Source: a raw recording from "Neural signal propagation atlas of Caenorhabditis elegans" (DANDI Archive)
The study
The authors activate single head neurons of C. elegans with light while imaging calcium across the head, to measure how activity passes between neurons and compare this with the anatomical wiring.

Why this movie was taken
It is one excerpt of many recordings collected for the atlas, not chosen for what it shows; it may be uneventful. Worm 8 is an immobilized, awake L4 larva, wild-type background (AML462), with nuclear GCaMP6s (brighter with more calcium) and the light-activated actuator GUR-3/PRDX-2 in its neurons. Left: fluorescence; small spots are neuronal nuclei, much larger blobs probably not neurons. Right: change from the first 7 s, orange up, blue down, saturating at ±60%, each frame averaged with the one before. Two-photon pulses: 7.5-8.0 s at RMDDL (ring 56% from left, 51% from top of each panel) and 38.3-38.8 s at an unidentified neuron (47%, 61%). The ring appears 3 s before a pulse and is red during it. Each frame is a maximum projection of about 25 planes, 2 per second, 0-58.99 s, so depth is lost. No motion or bleaching correction: movement gives paired orange and blue edges, and a flash only during a pulse may be artefact. Scale not recorded; the view may be rotated or mirrored.

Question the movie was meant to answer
Does calcium change in the targeted neuron or in other neurons around each pulse, and if so where, when and in which direction?

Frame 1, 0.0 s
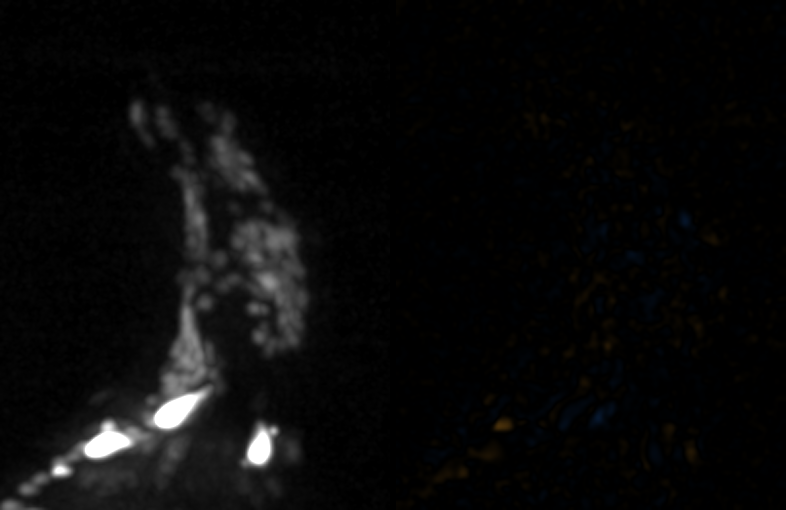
This is the head nervous system of a living L4 worm, whose neurons pack their cell bodies into ganglia around the pharynx and meet mainly in the nerve ring, through chemical synapses and gap junctions. Neuropeptides can also carry signals without direct wiring. GCaMP6s sits in the nuclei, so it shows each neuron's calcium as a delayed, smoothed report of its activity, while the neurites stay mostly dark. The crowded nuclei form two bands that are sparse toward one end, probably the nose, and a beaded row leads away at the other, probably the start of the ventral nerve cord. The three large, very bright bodies are probably not neurons.

The first pulse will drive GUR-3/PRDX-2 in RMDDL, a head motor neuron that helps bend the head, to depolarize it and raise its calcium. Any later change elsewhere would suggest signal spread, though awake neurons also fluctuate on their own.

For now the network is unstimulated. Individual nuclei sit only slightly above or below their own 7 s average, with weak rises and falls scattered among neighbours and no coordinated activity. The patches beside the large bodies are as likely to be slight movement as calcium.

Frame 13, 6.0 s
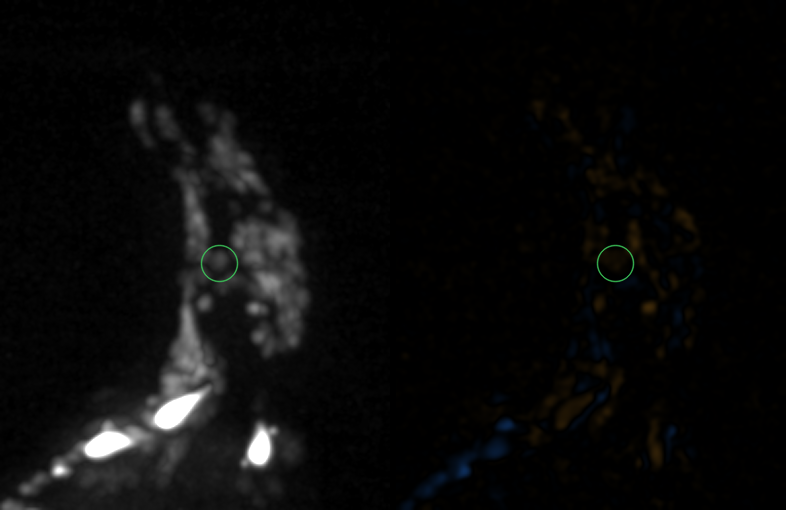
The head network is still running on its own, since no light has yet reached RMDDL. One small spot, abutting the large body next to the beaded row, is already losing signal steadily, from about a fifth above its 7 s average at the start to about a quarter below it by 6 s. Such a smooth, local fall could be a spontaneously active neuron returning toward rest, and it cannot be an effect of the coming pulse. No neuron shows a clear, sustained calcium rise: over the first five seconds other nuclei drift only weakly, in changing places. By 6 s, changes appear together across both bands of ganglia and around the large non-neuronal bodies, many as adjacent gains and losses along the edges of the same structures. That pattern suggests the head shifted slightly, probably through a small residual muscle contraction, rather than a wave of neural activity. The beaded row dims together, which fits the same shift.

RMDDL, now marked as the coming target, is already faintly above its average at 5 and 6 s. This may be spontaneous activity or movement, but it precedes the pulse, so a similarly weak signal afterward would not show a response. Two isolated nuclei nearby also brighten modestly, with the same ambiguity.

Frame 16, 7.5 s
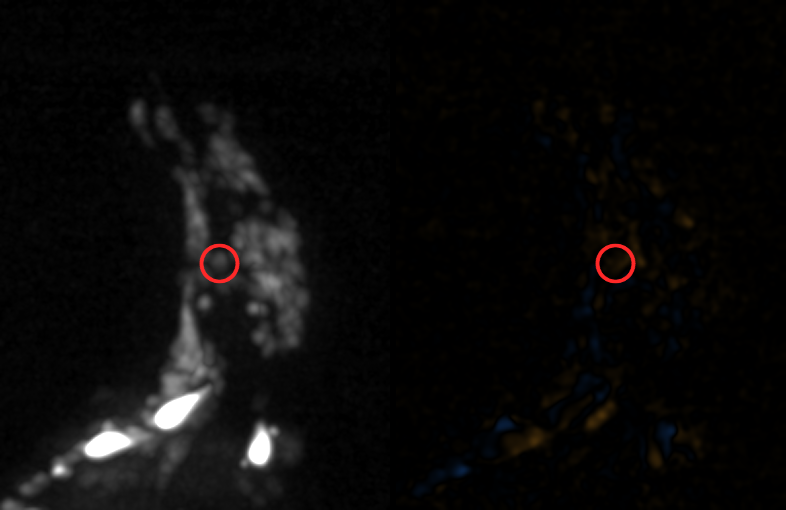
The pulse has just begun at RMDDL, and the neuron has not yet visibly responded. Its signal is only faintly above average, much as at 5 to 6 s; it fell to near average at 6.5 s and was edging back up by 7.0 s, before any light. Little more could be expected so soon: the light must first act through GUR-3/PRDX-2, probably via peroxide signalling, to depolarize the cell, and calcium must then build up in the nucleus and bind GCaMP6s. This frame is also averaged with one from before the pulse.

Elsewhere, the two isolated nuclei that had brightened sink back toward average before stimulation, so those changes were brief. The beaded row recovers within half a second, brightens slightly and partly dims again, while paired gains and losses persist beside the large non-neuronal bodies. Such fast reversals favour small head movements over a shared calcium fall. No other neuron shows a clear response.

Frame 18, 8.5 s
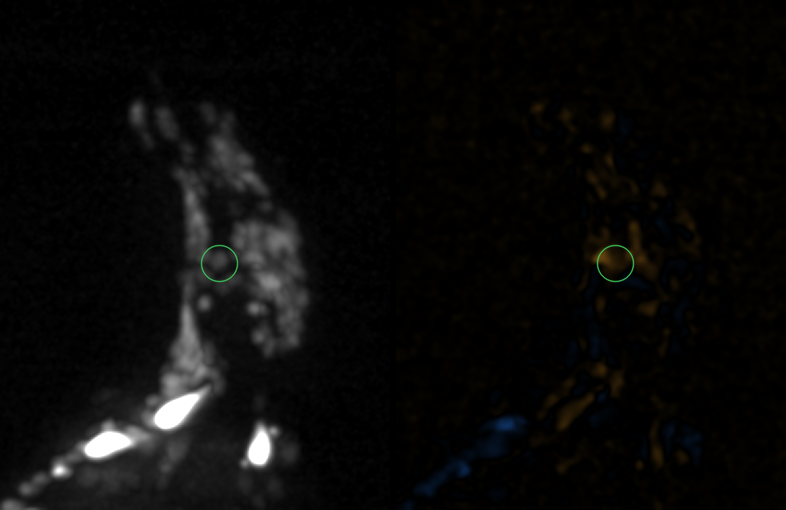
RMDDL brightens as the light reaches it, but this is not yet a demonstrated calcium response. Its signal peaks near 30% above average at 8.0 s, during the pulse, when the whole background brightens too, and falls to about 15% at 8.5 s. The stronger gain displayed at 8.5 s therefore includes pulse light carried over by averaging with the frame before. What remains is only a little above the 8% or so already present at 5 to 7 s. GUR-3/PRDX-2 drive may still be starting: in other worms of this study, stimulated nuclei flash with the pulse, sink back within a second, and gain calcium only 1.5 to 3 s after the light.

The gain is not confined to RMDDL. It is strongest at the nucleus's edge facing the thinner band of ganglia, and a narrow strip on the side of the thicker band also brightens, with a slight loss just beyond RMDDL. Scattered pulse light, neighbouring cells and a small shift could all contribute, so this is not evidence of signal spread.

The beaded row dims again with a head shift, while the small spot abutting the nearby large body continues its steady fall, now nearly 30% below average. No distant neuron clearly responds.

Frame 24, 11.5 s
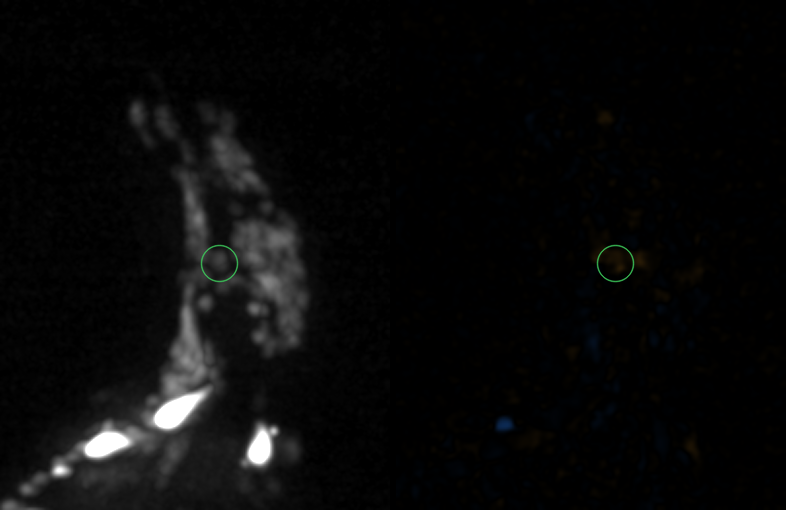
RMDDL keeps only a modest gain after the flash. From 9 to 11.5 s the whole nucleus averages about 17% above baseline, not far from the 8% seen just before the light, and the displayed gain is weaker at 9.5 to 10 s and again at 11.5 s. Within it, a small part on the side away from the probable nose starts to gain from about 10.5 s. That delay of about 3 s fits GUR-3/PRDX-2 drive slowly raising calcium, but the gain is still uneven and close to earlier fluctuations.

Beside RMDDL, on the side of the thicker band, a compact spot stands out from about 10 to 11 s. With no clear matching loss beside it, it could be a neighbouring active neuron. Tissue there was already rising before the light, so spontaneous activity explains it at least as well as stray light or coupling.

The beaded row recovers by about 10.5 s as the mixed gains and losses fade, supporting head movement as their cause. The small spot beside a large non-neuronal body stays low, about a third below average, continuing a fall that began before the pulse. No distant neuron clearly joins in.

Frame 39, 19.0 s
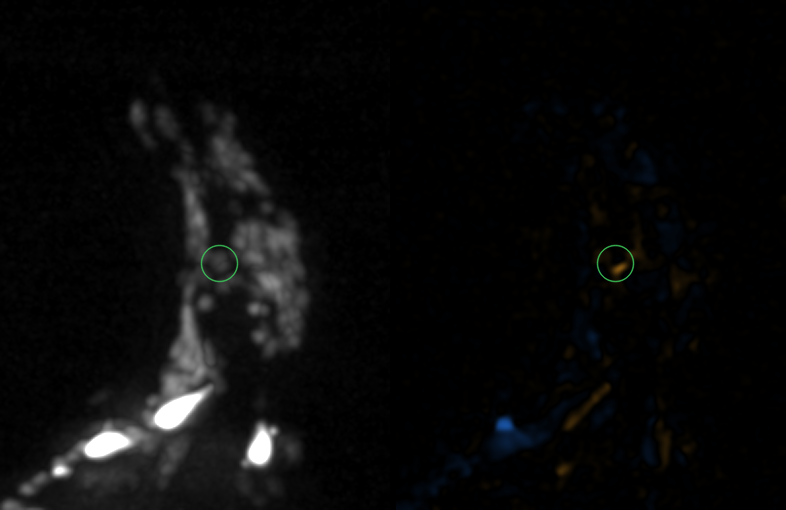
Part of RMDDL, or a dim cell overlapping it in depth, is probably gaining calcium in a slow response to the pulse. The gain that began near 10.5 s strengthens about 4.5 to 5 s after the light and from 13 to 19 s averages some 75% above that small region's dim baseline. In other worms of this study, stimulated nuclei likewise rise after a delay of seconds and stay high for tens of seconds, as expected if GUR-3/PRDX-2 signalling outlasts the light. Sideways displacement fits poorly, since the opposite edge of RMDDL loses nothing and the tissue has moved far too little. A change in depth is still possible, and the gain is confined to a narrow streak while the rest of the nucleus rises little.

The small spot beside a large non-neuronal body stays low and deepens smoothly, while the tissue around it changes back and forth. Its decline started before the pulse, so it may be a neuron quieting on its own, but not a response.

A small isolated spot beyond the large bodies also rises gradually here, possibly another active cell. The beaded row dims, recovers and dims again, consistent with repeated small head movements. Neurons in the thicker band fluctuate weakly, without a sustained, clear response to RMDDL.

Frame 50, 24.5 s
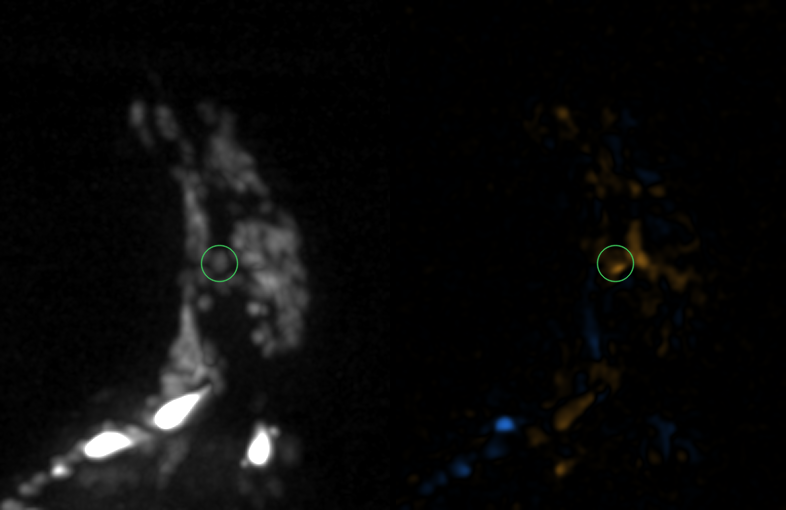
A group of neurons in the thicker band beside RMDDL may be gaining calcium together. A weak patch there is already raised by 20 to 22.5 s, then spreads by 23.5 s and strengthens at 24.5 s into a branching area that reaches RMDDL's edge, with little matching loss. Shared drive through synapses or gap junctions could do this, but it comes about 16 s after the pulse, so spontaneous network activity is at least as likely as spread from RMDDL. Movement also remains possible, because the nearest large body switches from loss to gain and the beaded row dims again at the same time.

Around 21 s the changes along the large bodies nearly vanish, suggesting the head was close to its starting position. RMDDL's streak and the low spot beside the large body persist even then, which weakens simple displacement and makes sustained calcium changes somewhat more plausible in both. RMDDL's gain remains small and mostly one-sided, though slightly broader at 24.5 s.

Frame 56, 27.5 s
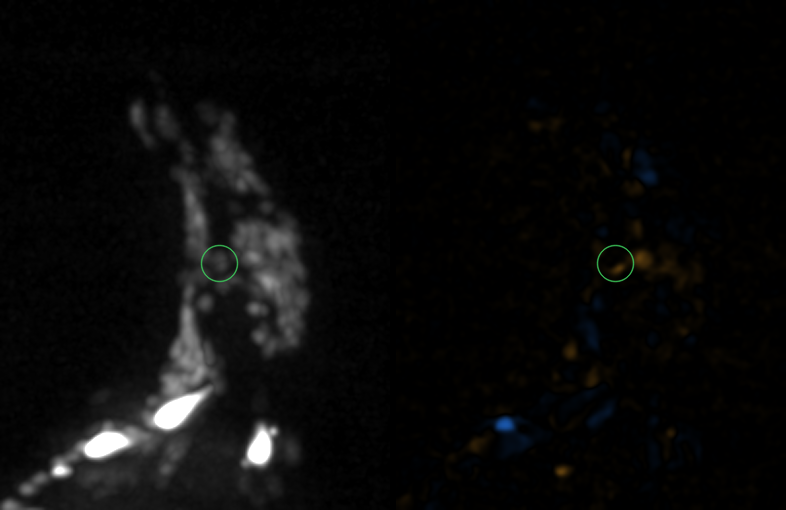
The joint calcium gain in the thicker band does not last. Its arm toward the probable nose shrinks from about 25.5 s and is almost gone by 27 s, leaving a compact spot beside RMDDL and a faint patch deeper in the band. Over the same seconds the nearest large non-neuronal body goes from gain to slight loss, so much of the broad pattern was probably displacement, which weakens the idea of a neuron group activating together. The compact spot persists through that reversal, so it is the better candidate for one or a few neurons with raised calcium, perhaps the cell that brightened at 10 to 11 s. Nearly 20 s after the pulse, spontaneous activity explains it as well as input from RMDDL.

RMDDL loses its slight broadening and keeps only its weak, one-sided streak, with no new rise. The low spot by the large body stays steady, while a strip of the thinner band remains mildly low, either from calcium decline or lasting displacement.

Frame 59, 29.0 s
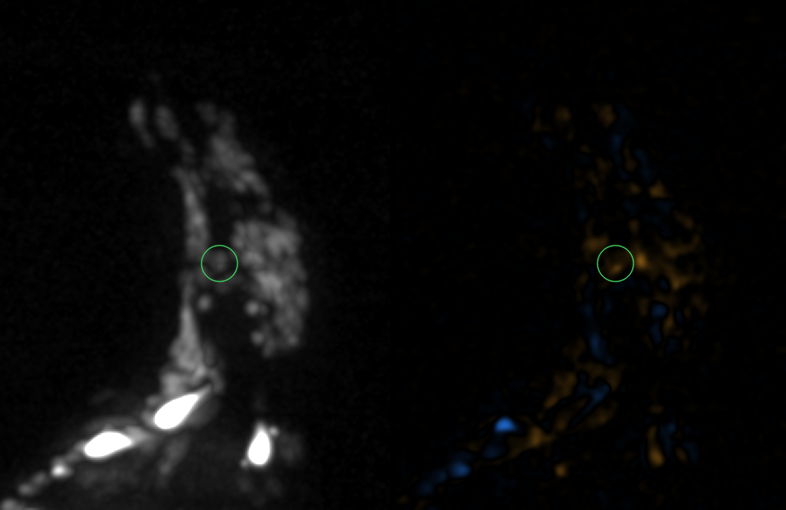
The head is probably moving again, and this explains most of the new change better than neural activity does. By 28.5 s, and more strongly at 29.0 s, small gains and losses appear side by side through both bands of ganglia and along all three large non-neuronal bodies, while the beaded row dims. A small residual muscle contraction would shift all these tissues at once.

The raised area in the thicker band beside RMDDL spreads again during this shift, as it did around 24.5 s. Its repeated coincidence with movement further weakens the idea of neurons activating together. The compact spot within it remains raised throughout, so it is still the better candidate for genuinely elevated calcium.

RMDDL shows no new sustained rise. Its streak gains a faint loss alongside at 28.0 s, fades at 28.5 s, then returns and broadens slightly as the head shifts. Movement therefore modulates the streak, but the gain comes back to its former level, so displacement does not explain the elevation itself. The low spot by the large body is unchanged.

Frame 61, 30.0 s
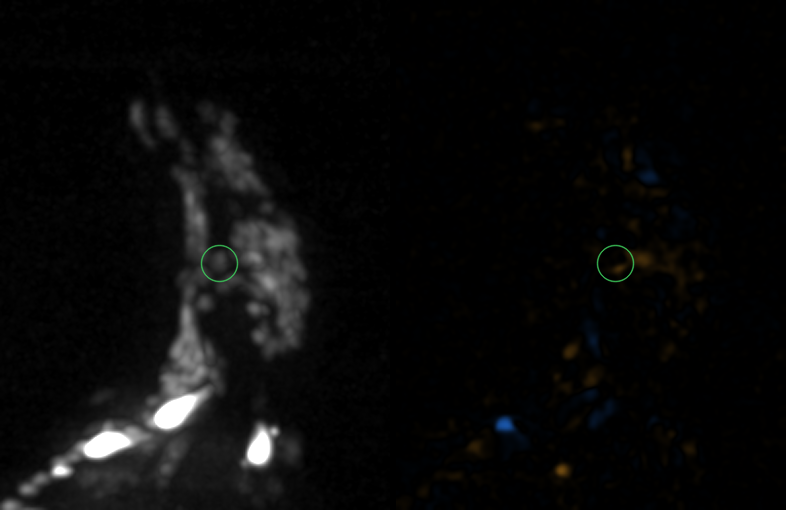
The head is settling back after its brief shift, and no neuron begins a clear new response. Between 29.0 and 30.0 s the paired gains and losses fade through both bands of ganglia and around the large non-neuronal bodies, while the beaded row goes from dim to near its average. A reversal this fast and this widely shared fits a small muscle contraction relaxing better than calcium clearing from many neurons at once, especially as GCaMP6s reports falling calcium slowly.

What survives the settling is more informative. The compact spot beside RMDDL weakens but stays raised, with a faint extension into the thicker band, so one or a few neurons there may hold elevated calcium. RMDDL keeps its narrow streak without a new rise, and the low spot by the large body persists. A small isolated spot beyond the large bodies also stays raised, as it has since about 13 s. Their histories separate them: the low spot began falling before the pulse, whereas RMDDL's streak began about 3 s after it and remains the only one with the timing of a direct response.

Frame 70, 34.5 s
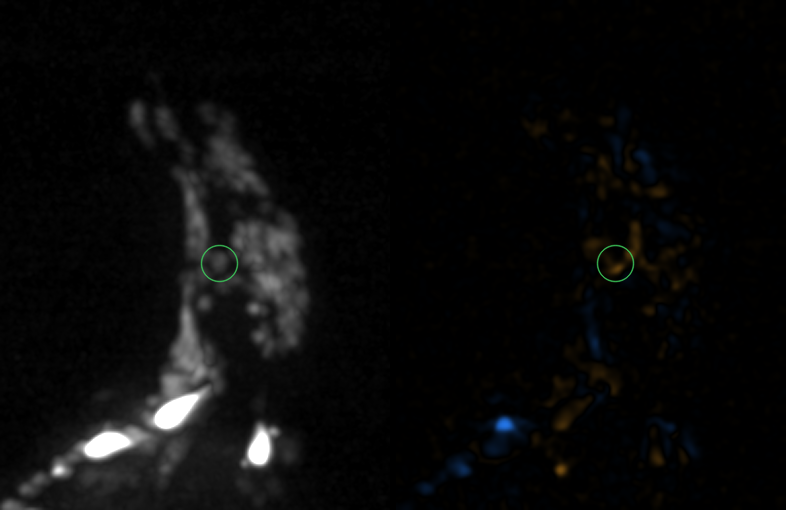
The head rests for a few seconds and then probably shifts again, with no new neuronal response. From 31.5 to 33.0 s changes across both bands stay weak; at 34.0 to 34.5 s gains and losses reappear together around all three large non-neuronal bodies, the beaded row dims, and the branching gain beside RMDDL returns, now also on its thinner-band side. This third coincidence with movement makes shared neural activation there still less likely.

The compact spot beside RMDDL fades into a faint smear by 33.0 s, before the shift. Its fall from nearly 60% above baseline around 25 s to about 20% now is gradual, as calcium being cleared would be, so a slow spontaneous transient in one or a few cells remains its best explanation. RMDDL's narrow streak persists but is somewhat weaker than at 19 to 24 s, consistent with a prolonged calcium elevation slowly subsiding.

The low spot and the isolated raised spot also persist through rest and shift. A strip of the thinner band near the next target stays mildly low, an unsettled baseline for judging the second pulse.

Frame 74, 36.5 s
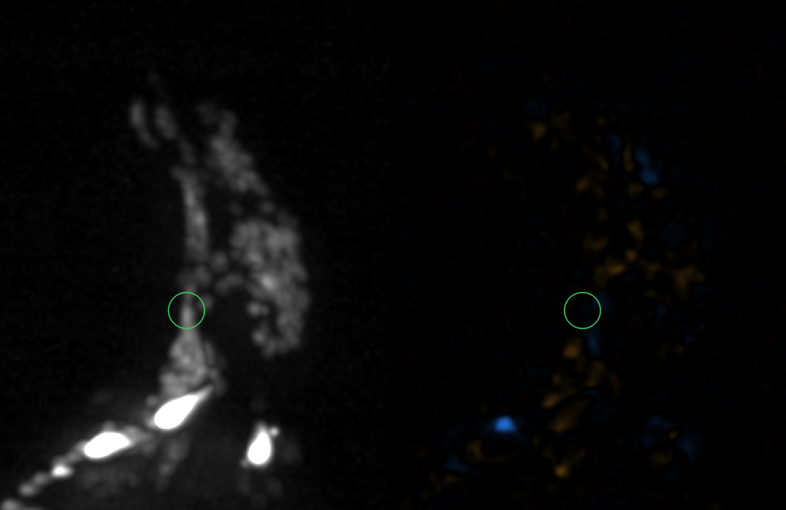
The head holds its shifted position for about two seconds, then relaxes, and no neuron shows a new response. From 34.5 to 36.0 s the gains and losses across both bands and around the large non-neuronal bodies barely change; at 36.5 s they weaken together while the beaded row recovers most of its signal. A small muscle contraction held and then released would do this, whereas calcium falling in many neurons would hardly be so synchronous.

RMDDL and the branching area around it also fade at 36.5 s, so most of that gain was probably displacement. A weak streak remains by RMDDL, and the low spot and isolated raised spot outlast the relaxation, as before.

The second target is now marked, before any light reaches it. Its surroundings are slightly low at 35.5 to 36.0 s and near average by 36.5 s, when a small spot brightens nearby, toward the large bodies. Because movement alone shifts this baseline, a weak rise after the pulse would be hard to trust.

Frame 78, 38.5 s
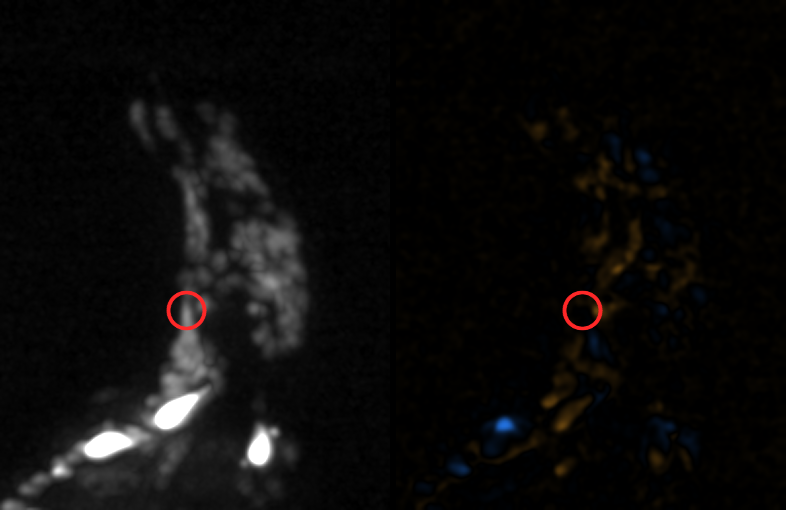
The light has just reached the second target, and that neuron shows no clear calcium rise of its own yet. Inside the target, signal is slightly low from 37.5 to 38.0 s and near average at 38.5 s. At its edge facing the thicker band, a patch that was low through 37.5 s becomes weakly raised at 38.5 s. This could be the start of a response in the target or an adjacent cell, but a faint brightening of the whole background in the same frame suggests some pulse light reached the detector. Whether the patch outlasts the light will be more telling.

The head also begins another small shift before the pulse. The beaded row brightens at 37.0 s and dims by 38.0 s, as gains return beside the nearest large body and lengthen around RMDDL's streak toward the probable nose. Because these changes precede the light, their strengthening at 38.5 s is not evidence of signal spread. The brightened spot near the target fades by 38.0 s, while the low spot persists.

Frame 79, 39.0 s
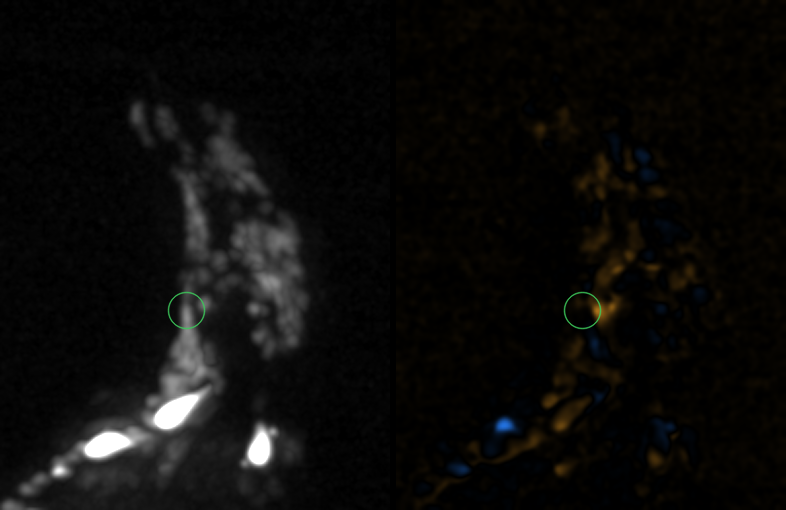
The light appears to have reached a small, round nucleus at the second target's edge, on the side facing the thicker band, but it is too early to call this a calcium response. The weak patch there at 38.5 s is clearly stronger at 39.0 s and extends a little toward the thicker band, while the gains around RMDDL and the nearest large body hold or weaken slightly. The increase is therefore local, unlike the earlier head shifts. The background is still brightened even in the newest half-second, so pulse light contributes to this frame directly as well as through averaging. In other worms of this study, stimulated nuclei flash like this during the pulse and gain calcium through GUR-3/PRDX-2 only 1.5 to 3 s later.

The elongated nucleus at the target's centre changes much less. The round nucleus may therefore be the intended cell, slightly displaced, or a neighbour caught by the light. A fall back followed by a new rise over the next seconds would be the mark of a real response.

The low spot persists, and no distant neuron clearly joins in.

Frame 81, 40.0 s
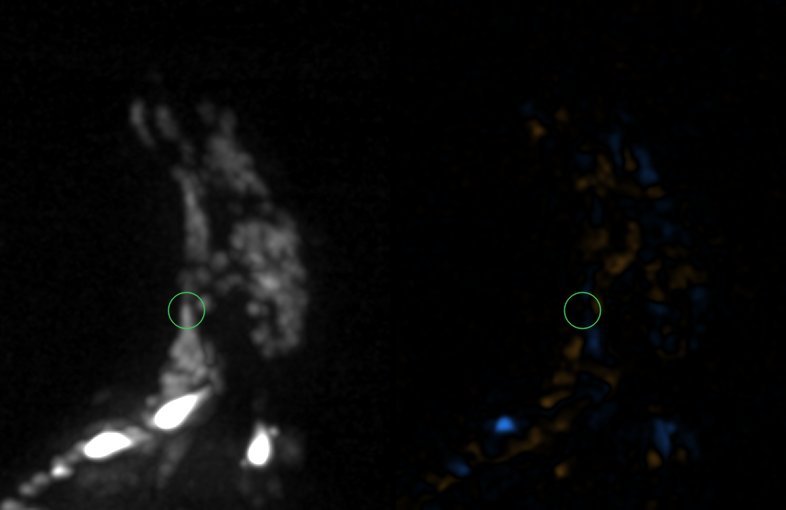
The flash at the round nucleus beside the second target is ending, and no clear calcium response has emerged from it yet. Its gain drops sharply by 39.5 s and only a faint trace is left at 40.0 s, by which time the background brightening has also gone. Nuclear GCaMP6s reports falling calcium over seconds, so a signal lost this fast, just after the light, was mostly pulse light reaching the detector. This does not count against a response: in other worms of this study, stimulated nuclei also sink back within a second of the pulse before calcium climbs. The round nucleus also remains above the low level it had just before the light, though head movement shifts that baseline.

The elongated nucleus at the target's centre stays near average, while a strip beside it becomes slightly low. The gains across the thinner band and along the nearest large non-neuronal body weaken as losses grow at the isolated large body, which fits another small head shift rather than inhibition. RMDDL's streak dims but remains, and the low spot persists. No other neuron clearly joins in.

